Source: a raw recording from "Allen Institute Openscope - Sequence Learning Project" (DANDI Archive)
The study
Head-fixed mice on a running wheel passively watch three 2 s greyscale natural movie clips (A, B, C) while a multi-plane two-photon microscope images four visual cortical areas at two depths each. Random-order sessions come before and after training sessions with the fixed sequence A-B-C. The collection was made to ask whether cortical neurons come to predict a learned sequence, and whether this is common to several areas.

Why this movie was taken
It is an excerpt of a training session, repeats 228-238 of 500, about 23 min in; two earlier training sessions are on record. Awake male mouse 703100, 139 days old, Cux2-CreERT2;Camk2a-tTA;Ai93: GCaMP6f in upper-layer excitatory neurons brightens when a cell fires. One plane in lateromedial visual cortex (LM), 265 µm deep. Left: fluorescence. Right: dF/F against each pixel's median in this clip, black 0% to white +31%; flickering speckle is noise. 142 frames over 59.25 s, about 0.42 s apart, each averaging 4 raw frames, so fast events are blurred; smoothed; 1.19 µm per pixel. Clips run back to back: A starts at 4.8 s and about every 6 s after, B and C follow 2 and 4 s later. Mean running speed per 3 s is 12-36 cm/s. Not chosen for its content.

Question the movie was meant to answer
Does fluorescence in this LM field change during the repeated sequence, where and when, and does any change follow particular clips?

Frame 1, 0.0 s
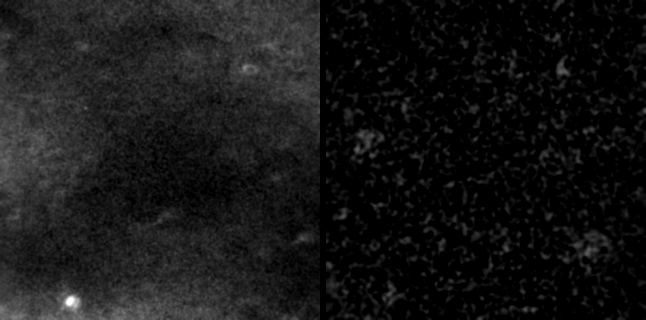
Upper-layer excitatory neurons of LM, a higher visual area driven by primary visual cortex and by recurrent and feedback input, are being read out through their calcium. Each spike opens voltage-gated channels, and calcium binding brightens GCaMP6f, which rises within tens of milliseconds and decays over hundreds, so a brief burst should span only a frame or two here. At 265 µm the plane probably lies in deep layer 2/3 or near layer 4. After hundreds of A-B-C repeats, the test is whether cells fire to a particular clip or ahead of it, against the background drive that locomotion gives mouse visual cortex.

By the stated timing, clip A should be a little over a second in, and the field is mostly quiet. Few somata stand out from diffuse neuropil; one shows the ring expected when GCaMP stays out of the nucleus. A compact, very bright body shows no comparably strong dF/F, so its brightness is probably resting indicator level rather than firing. Two faint dF/F patches, broader than a soma, suggest weak activity in neuropil or out-of-focus cells. A crescent at one edge of the ringed cell could be slight tissue movement. One frame cannot tie any of this to clip A.

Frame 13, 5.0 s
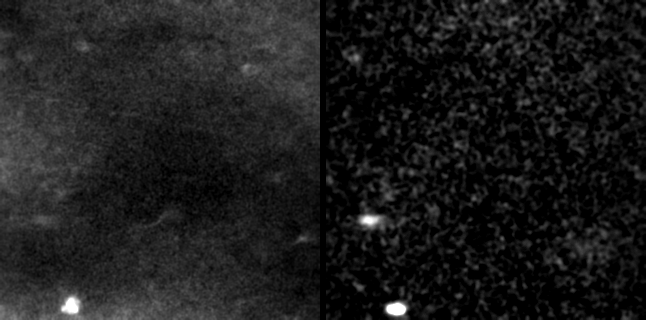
Activity in this plane is sparse: one or a few excitatory cells at a time are active, while most of the field stays near its median. This is the usual sparseness of upper-layer cortex, where strong inhibition keeps most cells below threshold. At 0.8 s a single soma brightened strongly, and by 1.7 s it had faded, as GCaMP6f would after a brief burst. Its peak falls at B's onset, probably too early for a B response, so late-A, anticipatory or spontaneous firing all remain possible. The ringed cell rose next, at 1.3 s, about 0.5 s into B, and was back near its median one frame later; that lag would suit a visual response to B. A weaker spot appeared at 1.7 s.

From 2.5 s a source adjoining the very bright body brightened past the ceiling, dimmed at 3.4 s, then recovered, spanning late B, C and A. The body's own core stayed near its median and the rest of the field kept its position, so repeated firing by a neighbour fits better than movement. Another compact site was faint at 4.2 s, before A, and strong at 5.0 s, so A's onset did not start it. One pass cannot establish clip preference.

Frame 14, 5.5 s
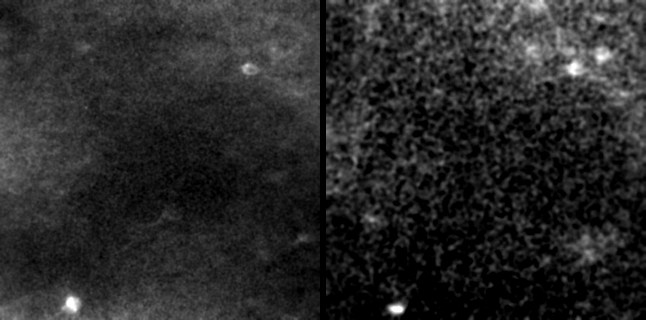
Neuropil, and probably several neurons, became more active together in one part of this LM plane, a shift from the earlier one-cell-at-a-time pattern. About 0.7 s into clip A, neuropil dF/F reached about +8% in the half of the field around the ringed cell but only about +1% on the opposite side; a weak rise had begun one frame earlier. Within it the ringed cell and a nearby soma-sized site brightened most, with a weaker third site beside them. Across the field, the broad patch faintly seen at 0.0 s also returned.

Neuropil signal pools many axons and dendrites, so shared visual input at A's onset, spreading through local recurrent connections, would fit. An increase in running would not: this falls in the slowest stretch so far, about 12 cm/s, although an arousal change or slowing itself remains possible. The field did not shift, and movement would hardly give so graded and broad a rise. The compact site that peaked at 5.0 s has dropped to less than half, as GCaMP6f would after a short burst. Later A onsets must show whether this recurs.

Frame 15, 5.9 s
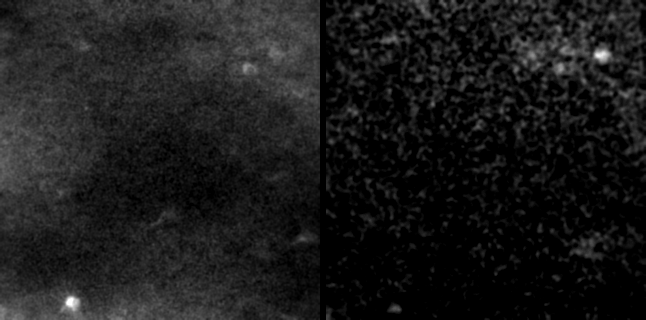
The broad rise in this LM plane is subsiding unevenly: about 1.1 s into clip A, neuropil around the ringed cell has fallen from about +8% to +3%, and on the opposite side it is back below its median. Shared drive at A's onset was therefore short, because GCaMP6f decay over hundreds of milliseconds accounts for much of what remains.

One active soma stands out. That neighbour stayed bright while the ringed cell dropped to near its median, so the two did not share one time course. The neighbour probably kept firing or fired a larger burst, whereas the ringed cell's drive ended. Lateral inhibition following a shared input could narrow activity this way, but inhibitory cells are unlabelled here.

The source adjoining the very bright body also faded in this frame, after more than three seconds of activity, while the body's core was unchanged and the field held its position. Movement is therefore a poor explanation for either decline. The neighbour's persistence makes it a candidate for a clip A response. B has not started, so these declines are not B-driven.

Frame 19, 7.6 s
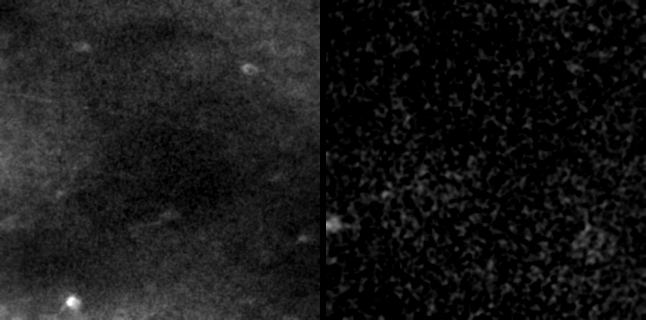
Activity in this LM plane returned to brief, scattered firing as clip A gave way to B at about 6.8 s. The neighbouring soma faded at 6.3 s and was barely above its median by 6.7 s, the decay GCaMP6f would give after a burst. Neuropil cleared around the ringed cell by 6.3 s and dipped below its median late in A.

Other sites then took turns: an elongated body or process peaked at 6.3 s, late in A, and a field-edge site near the very bright body at 6.7 s. The ringed cell rose at 7.1 s, about 0.3 s into B, and was fading at 7.6 s. Its dF/F formed a ring, as cytoplasmic GCaMP would, and this is its second early-B rise after the one at 1.3 s. A soma about 80 µm from it rose weakly in the same frame, so both may have received drive from B's onset. At 7.6 s another site brightened at the field edge, with a faint diffuse rise in nearby neuropil. Since the ringed cell also rose during A, clip B selectivity is unproven.

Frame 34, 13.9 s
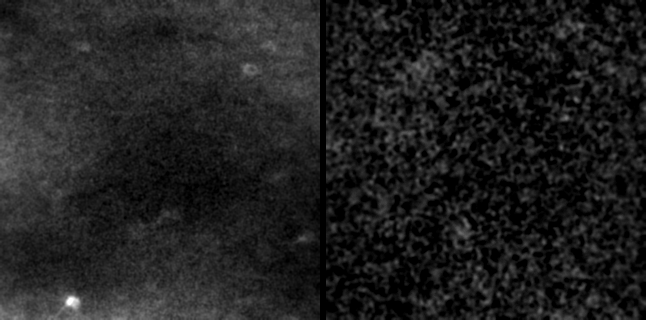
Neuropil across most of this LM plane became more active during clip B: dF/F was below its median at 12.6 s, just before B, and about +2.5% almost everywhere by 13.9 s, about 1.1 s into it. Many axons and dendrites were probably driven together, by the clip or by an arousal fluctuation. A faint, patchier rise accompanied the previous B at 7.6 to 8.4 s, so a link to B is worth testing.

Clip A at 10.8 s brought a smaller neuropil rise, about +1.7% around the ringed cell at 11.3 s, near the phase of the strong one at 5.5 s. Its shape recurs, but neither the ringed cell nor its neighbour repeated their firing, which weakens them as A responders.

The strongest soma was the one about 80 µm from the ringed cell, at 9.2 s, 0.4 s into C; its signal had mostly cleared by 9.7 s, as a brief burst would. Sites near the very bright body were active late in C and at A's onset. A field-edge site brightened at 12.6 s, late in A, close to the one active in B at 7.6 s; if it is the same cell, its firing is not locked to one clip.

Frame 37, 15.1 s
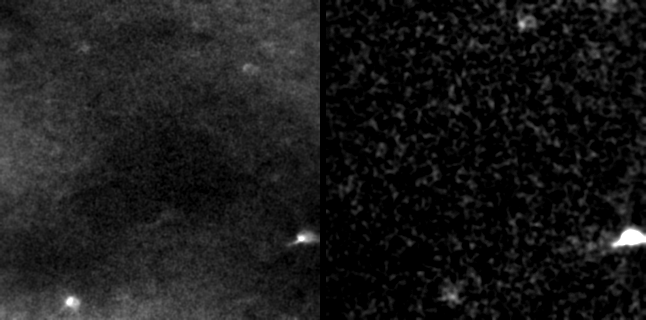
One excitatory neuron at the field edge fired the strongest burst so far. The cell was near its median at 14.3 s, clearly up by 14.7 s, and past the +31% ceiling at 15.1 s, so calcium was still accumulating, probably from repeated spikes. A tapering process brightened with the soma, as expected when spikes carry calcium into a proximal dendrite. The rest of the field kept its position and sharpness, so a focus shift is an unlikely cause.

The burst straddles the B-to-C change at about 14.8 s. Late-B drive, anticipation of C, a fast C-onset response and spontaneous firing all remain possible, because frame averaging blurs the start. No comparable burst of this cell was seen at the previous C, so the coming transitions are the test.

A different cell looks more like a C responder. The soma about 80 µm from the ringed cell rose as a ring at 15.1 s, 0.3 s into C, as it had 0.4 s into the previous C at 9.2 s. Two C onsets in a row suggest visual drive rather than chance. The broad neuropil rise of clip B faded over the same interval, so neither cell's firing accompanied a field-wide increase.

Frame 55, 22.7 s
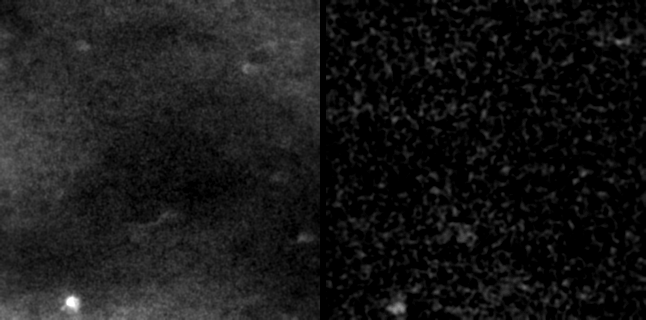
The edge neuron stopped firing strongly and cleared its calcium over about 2 s. Its dF/F was modest by 16.4 s, barely raised at 17.6 s and at its median by 18.9 s. That tail is long for one brief GCaMP6f transient, so a large spike burst, perhaps with a few later spikes, is likely.

The next B-to-C change, at 20.8 s, did not bring a comparable burst: the cell was still near its median at 21.4 s. This weakens reliable C driving or anticipation there. The soma about 80 µm from the ringed cell, however, rose weakly again at 21.0 s, 0.2 s into C, a third C onset in a row, so it remains the better C candidate.

A different soma was strongly active at 16.4 s, late in C, and nearly silent one frame later. Neuropil around the ringed cell rose to about +2% at 17.2 s, 0.4 s into A, the third A onset with such a rise; during B it rose only about +0.6% at 20.2 s. The source adjoining the very bright body lit up weakly at 16.8 and 22.7 s, both times as C gave way to A.

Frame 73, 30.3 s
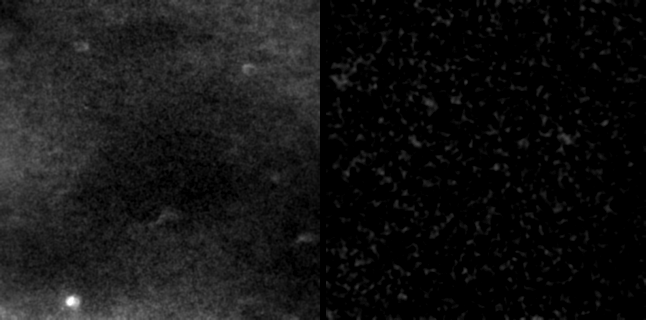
A neuron almost invisible at rest fired a large burst late in clip A, and the very bright body followed early in B. The first cell, on the ringed cell's side of the field, passed the +31% ceiling at 24.4 s, 1.6 s into A, with thin dendrite-like processes, and was already decaying at 25.2 s. Late-A drive, anticipation of B or spontaneous firing are possible.

The very bright body was at its median through 24.8 s, exceeded the ceiling at 25.2 s, about 0.4 s into B, and was still raised at 26.5 s. Its core and fine processes brightened, unlike the source adjoining it, so it is a firing neuron and its brightness is not only resting indicator. The two cells did not fire together, so they do not show shared B-onset drive.

The soma about 80 µm from the ringed cell rose at 27.3 s, 0.5 s into C, a fourth C onset in a row. Neuropil around the ringed cell rose almost 2% early in A again, at 23.5 and 29.4 s, without a response of that cell. By 30.3 s, late in A, neuropil was unusually low, as it had been late in earlier A clips, so drive probably drops after the brief onset rise.

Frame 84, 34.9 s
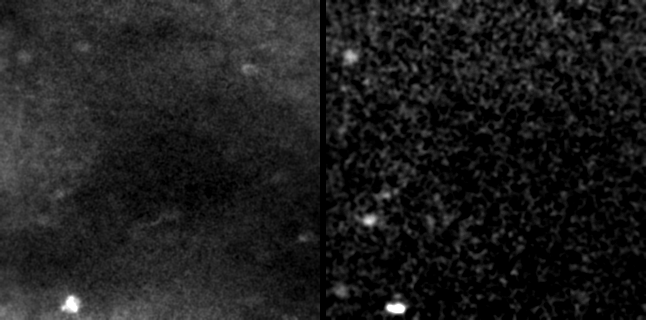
One soma keeps following clip C, while several others rose together at the C-to-A change. The soma about 80 µm from the ringed cell, only faint at 31.1 s early in B, fired strongly at 33.2 s, about 0.4 s into C, and had mostly cleared by 34.0 s, as a brief burst would. It has now risen within about 0.5 s of five C onsets in a row, so visual drive by C's opening frames is likely. Another soma, at the field edge, fired at 33.6 s.

Neuropil was low at 31.1 s, rose about 1% almost everywhere at 31.9 s, 1.1 s into B, and was back down by 32.8 s. Small rises at this phase of the four earlier B clips support a weak B link.

The source adjoining the very bright body was already strong at 34.5 s, 1.7 s into C, and stayed so at 34.9 s, while the body's core barely changed; A did not start it. At 34.9 s two separate somata brightened and neuropil rose, about +3% around the ringed cell. A lies only about 0.1 s in, so late-C drive, anticipation or spontaneous firing is possible for the somata.

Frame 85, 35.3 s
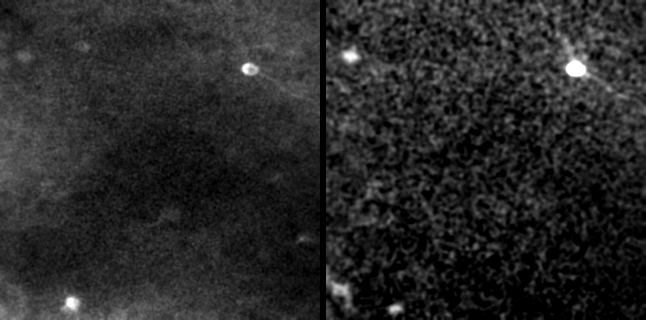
The ringed cell fired its strongest burst so far, about 0.5 s into clip A. It was near its median at 34.9 s and beyond the +31% ceiling one frame later. A thin, uneven process leading away from it and a fainter one on another side brightened too, probably dendrites in which back-propagating spikes opened calcium channels. The soma kept its dark nucleus while its rim brightened and the field kept its position, so firing fits far better than refocusing.

Neuropil rose to nearly +7% in the half of the field around this cell and about +2% on the other side, much as at 5.5 s, 0.7 s into A. The A onsets in between brought rises of just under 2%, so A-onset drive of the neuropil looks recurrent though variable. Both large rises fell when the mouse ran slowly, about 12 to 14 cm/s, so faster running did not cause them. The ringed cell itself stayed silent at those other A onsets, so its firing is not reliable.

One opposite-side soma stayed active across the A onset, so A did not start its firing. Another site faded, the signal beside the very bright body weakened, and a corner patch grew, so the field did not respond uniformly.

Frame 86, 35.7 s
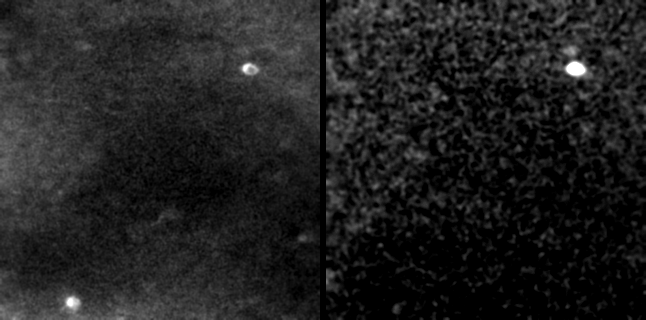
The ringed cell still holds high calcium 0.9 s into clip A, while its surroundings begin to quieten. Its dF/F display remains past the +31% ceiling, but the raw fluorescence of its soma has slipped from about 48% to 40% above its resting level, so calcium entry has slowed and clearance is starting to win. A large burst with a few continuing spikes would fit.

Its long thin process has faded almost to background. Thin dendrites have much membrane for their volume and generally clear calcium faster than somata, so this is the expected order if firing has slowed. The fainter process on the other side has become a compact patch separated from the soma; the rest of the field shows no matching focus change, so uneven dendritic clearance is a reasonable reading, though a small local shift is possible.

The opposite-side soma that was active across A's onset has faded to a weak signal, and the corner patch and the site beside the very bright body are nearly gone. Neuropil has cleared in the far half of the field but is still about +5% around the ringed cell, so shared drive at A's onset is waning rather than over.

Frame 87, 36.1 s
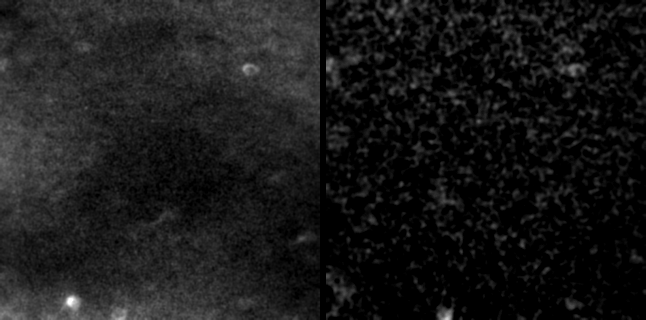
The ringed cell's burst has ended. By 1.3 s into clip A its soma has fallen from about 40% above resting level to about 7%, a weak, partial ring, so the cell is pumping and buffering calcium away with little new spiking. That drop in one 0.42 s frame implies a decay constant near 0.25 s, which is plausible for GCaMP6f if strong firing had stopped by about 35.7 s. It makes sustained firing through A unlikely, and no wider focus change is needed to explain it. The patch beside the cell is fainter and more diffuse.

Neuropil has fallen to under 2% around this cell and is below its median in the far half of the field, so the shared rise lasted little more than a second after A's onset, again as at 5.5 s.

Meanwhile a different soma-sized site brightened at the field edge near the very bright body, which stayed near its median. It is at the place that lit up at 6.7 s, also in the second half of A, so it could be a neuron firing late in A. Other A clips without a clear rise there make this only a candidate.

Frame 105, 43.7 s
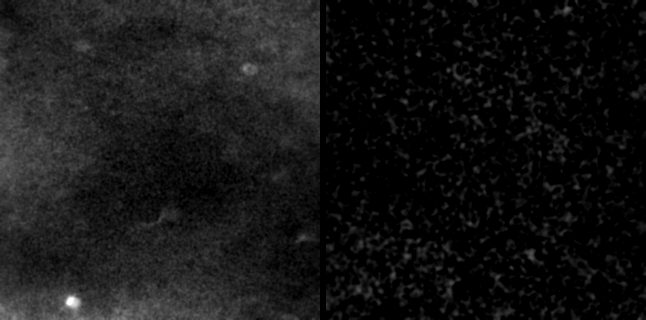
Firing stayed sparse, but two cells returned at phases they had used before. The ringed cell was active again at 37.0 to 37.4 s, up to 0.6 s into B, near the phase of its 1.3 and 7.1 s rises, and back at its median by 38.7 s. It did not respond at 41.2 s, 0.4 s into the next A, so reliable A-onset drive of this cell is less likely.

A soma almost invisible at rest exceeded the +31% ceiling at 42.4 s, 1.6 s into A, and had cleared by 43.7 s. It is the cell that burst at 24.4 s, at the same phase, though not in the two A clips between. Late-A drive or anticipation of B could produce this; two passes cannot separate them.

The soma that has followed C onsets rose only weakly at 39.1 to 39.5 s. Two other cells fired late in C, at 40.3 s; one had also fired late in B, at 38.2 s. The source adjoining the very bright body lit up at 38.7 s, late in B, and from 40.3 to 41.2 s, late C into A, while the body's core stayed near its median, so neighbouring firing fits better than focus shifts.

Neuropil rose in part of the plane late in C and more broadly early in A, then fell well below its median at B's onset and stayed low at 43.7 s, weakening the B link.

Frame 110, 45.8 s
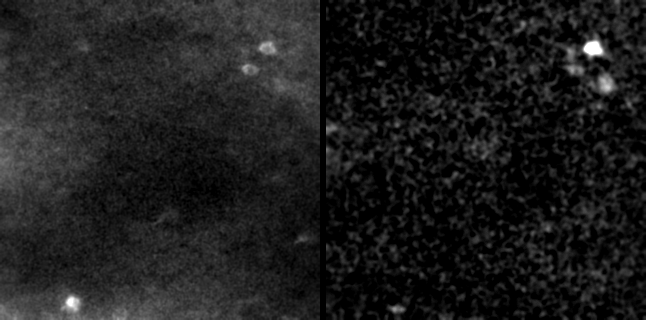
LM shifted from near-silence to clustered firing early in clip C. One soma near the ringed cell, almost invisible through 45.0 s, was bright by 45.4 s, 0.6 s into C, and passed the +31% ceiling at 45.8 s. Its signal was still building, which suggests repeated spikes. It is not the neighbour that fired at 5.5 s, which lies about 15 µm away. Its ringed neighbour was already visible and rose only weakly, so refocusing is an unlikely cause.

The second soma, which peaked at 45.4 s and had nearly cleared one frame later, is the one about 80 µm from the ringed cell that has risen early in every full C clip since 9.2 s. Its strong response here again fits visual drive by C. A broader, out-of-focus patch appeared nearby at 45.8 s, so the cells did not fire in unison. Neuropil rose 1 to 2% across much of the plane from 45.4 s, so shared C drive or an arousal fluctuation would fit; running was slow, near 14 cm/s.

The source adjoining the very bright body lit up at 44.5 and 45.0 s, then faded, beginning 1.7 s into B. Late-B drive or anticipation of C is possible, but its activity late in C argues against strict B selectivity. The body's core stayed at its median, so this is not the body shifting in focus.

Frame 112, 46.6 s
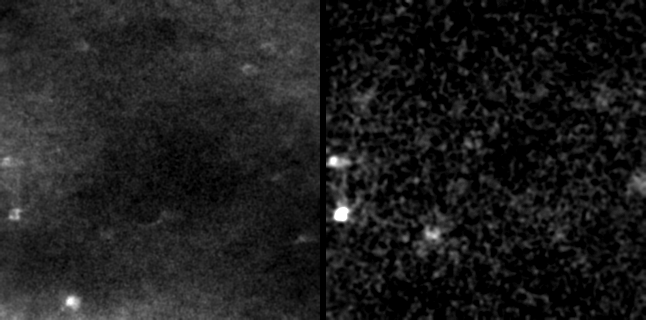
Activity in this LM plane passed to different neurons late in clip C. The soma beside the ringed cell dropped from beyond the +31% ceiling to a weak signal at 46.2 s and was near its median by 46.6 s, so its strong firing probably ended around 45.8 s. Neuropil fell with it, then partly recovered. A central site and one at the field edge rose only at 46.2 s, as brief bursts would; the edge site had fired late in A at 6.7 and 36.6 s, so it is not tied to A alone.

At 46.6 s, two cells across the field fired together, both unremarkable one frame earlier; the stronger passed the ceiling. A faint thin process runs between them, possibly a dendrite, but it does not show that they are connected. A third, weaker soma brightened nearby. The field kept its position and the other outlines held, so such abrupt, strong rises fit spiking.

Clip A starts about 0.2 s later, so A did not trigger this firing. Late-C drive, anticipation of A and spontaneous bursts remain possible. Several sites also rose around the C-to-A change at 34.9 s, but one similar phase is weak evidence for prediction.

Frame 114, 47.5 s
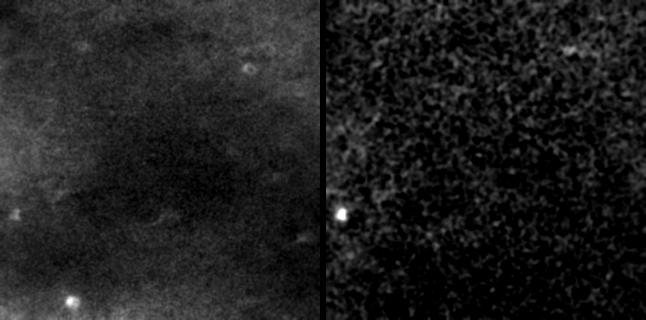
The two cells that fired together late in C have separated: one has cleared most of its calcium while the other stays loaded into clip A. The weaker cell was down to a faint trace by 47.1 s and near its median by 47.5 s, as one brief burst would give. The stronger cell remains beyond the +31% ceiling 0.7 s into A, but its bright area has shrunk and its raw fluorescence has fallen from about 38% to 21% above rest, so calcium is falling. A larger burst, or a few later spikes, would explain the delay; A did not start it. The faint process between them also faded, and the third soma cleared.

Neuropil is now about +3% in the half of the field around the ringed cell and near its median on the other side. Every A clip so far has brought a rise within its first second, usually on this side, and this is the third largest. As at 5.5 and 35.3 s the mouse was running slowly, so shared visual drive at A, strongest at low speed, is now a good explanation. A weak site beside the ringed cell brightened, but the cell itself stayed near its median, another miss at this phase, so the A drive does not reliably make it fire.

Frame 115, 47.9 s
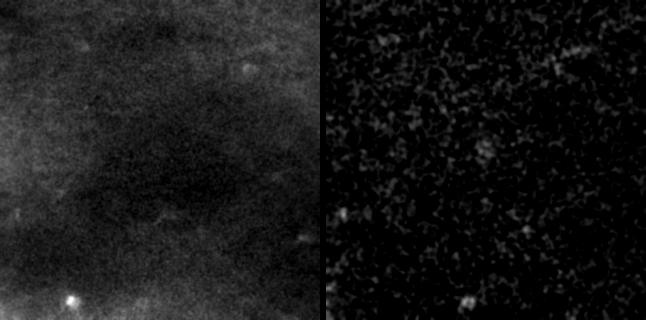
The cell that stayed loaded after the late-C burst has now cleared most of its calcium. By 1.1 s into clip A it has dropped from beyond the +31% ceiling to a small, weak signal, and its soma has dimmed in the raw fluorescence. Pumps and buffers now outpace calcium entry, so any later spiking has probably slowed or stopped. This favours a burst carried over from late C, perhaps with a few added spikes, over sustained clip A firing.

Neuropil around the ringed cell fell back to its median in the same step, somewhat faster than after the larger rises at 5.5 and 35.3 s. The whole rise again fits within about the first second of A, as expected of a brief input at the clip's opening rather than of sustained activity. An elongated signal beside the ringed cell may be a process, the last trace of that drive. Two faint soma-sized patches, one near the field's centre, suggest weak or out-of-focus activity, too small to assign to A.

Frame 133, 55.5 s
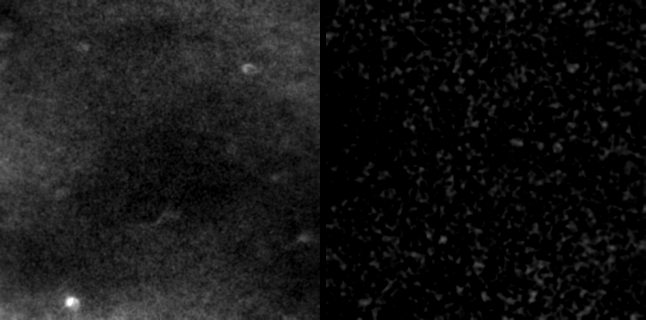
The ringed cell was active early in clip B again, modestly, at 49.2 s, about 0.4 s in, and weakly at 55.0 s, 0.2 s in, fading by 55.5 s. With 1.3, 7.1 and 37.4 s this makes early B its most frequent phase, though no rise came at 19.3, 25.2 or 31.1 s. The soma that usually follows C fired more strongly with it at 49.2 s, then only weakly at 51.3 s, 0.5 s into C. Its preference for C onsets is therefore strong but not exclusive; both B and C may open with features that drive it.

Neuropil rose about 1.5% late in B at 50.0 s and about 2% around the ringed cell early in A at 53.4 s, another A clip with that rise, then was low at 55.5 s.

A different neuron, cut by the field edge, was already beyond the +31% ceiling at 52.5 s, late in C, so A did not start its firing. It had also fired late in C at 40.3 s, so late-C drive or anticipation of A is possible. It stayed bright at 54.2 s and had cleared by 55.5 s, suggesting a large burst or later spikes. Other outlines held, so spiking fits. The cell that burst late in A at 24.4 and 42.4 s rose weakly at 54.6 s, again late in A.

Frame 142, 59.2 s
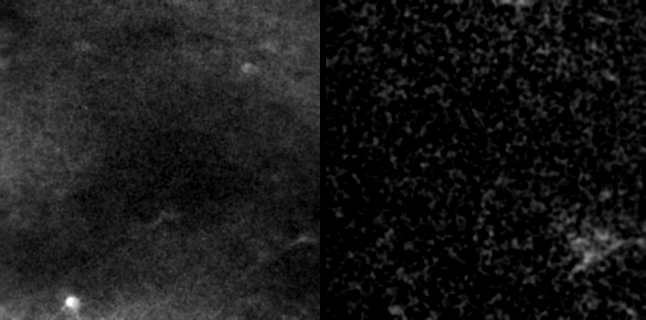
A branching patch of dendrites or neuropil at the field edge became active 0.4 s into clip A, about +8%, although it was near its median one frame earlier. Diffuse dF/F surrounds an elongated process, as a partly out-of-focus dendritic arbor loading calcium might. The same pattern was present at 5.5 s, also early in A, and faintly at 0.0 s, later in A, so local input during A is possible. The ringed cell showed no clear dF/F rise, another miss at A.

The source adjoining the very bright body lit up at 56.3 and 56.7 s, late in B, and at 58.4 and 58.8 s, late in C. It has brightened, often weakly, at most C-to-A changes and at fewer B-to-C changes, so it favours the end of a clip; visual drive by those final frames and anticipation both fit. The soma that follows C rose weakly at 57.1 to 57.6 s.

Neuropil rose weakly but widely at 58.8 s, within a frame of A's onset. Across the clip, firing is sparse, yet two signals do follow clips: neuropil early in A and one soma early in C. Fixed order alone cannot show that either is a prediction.

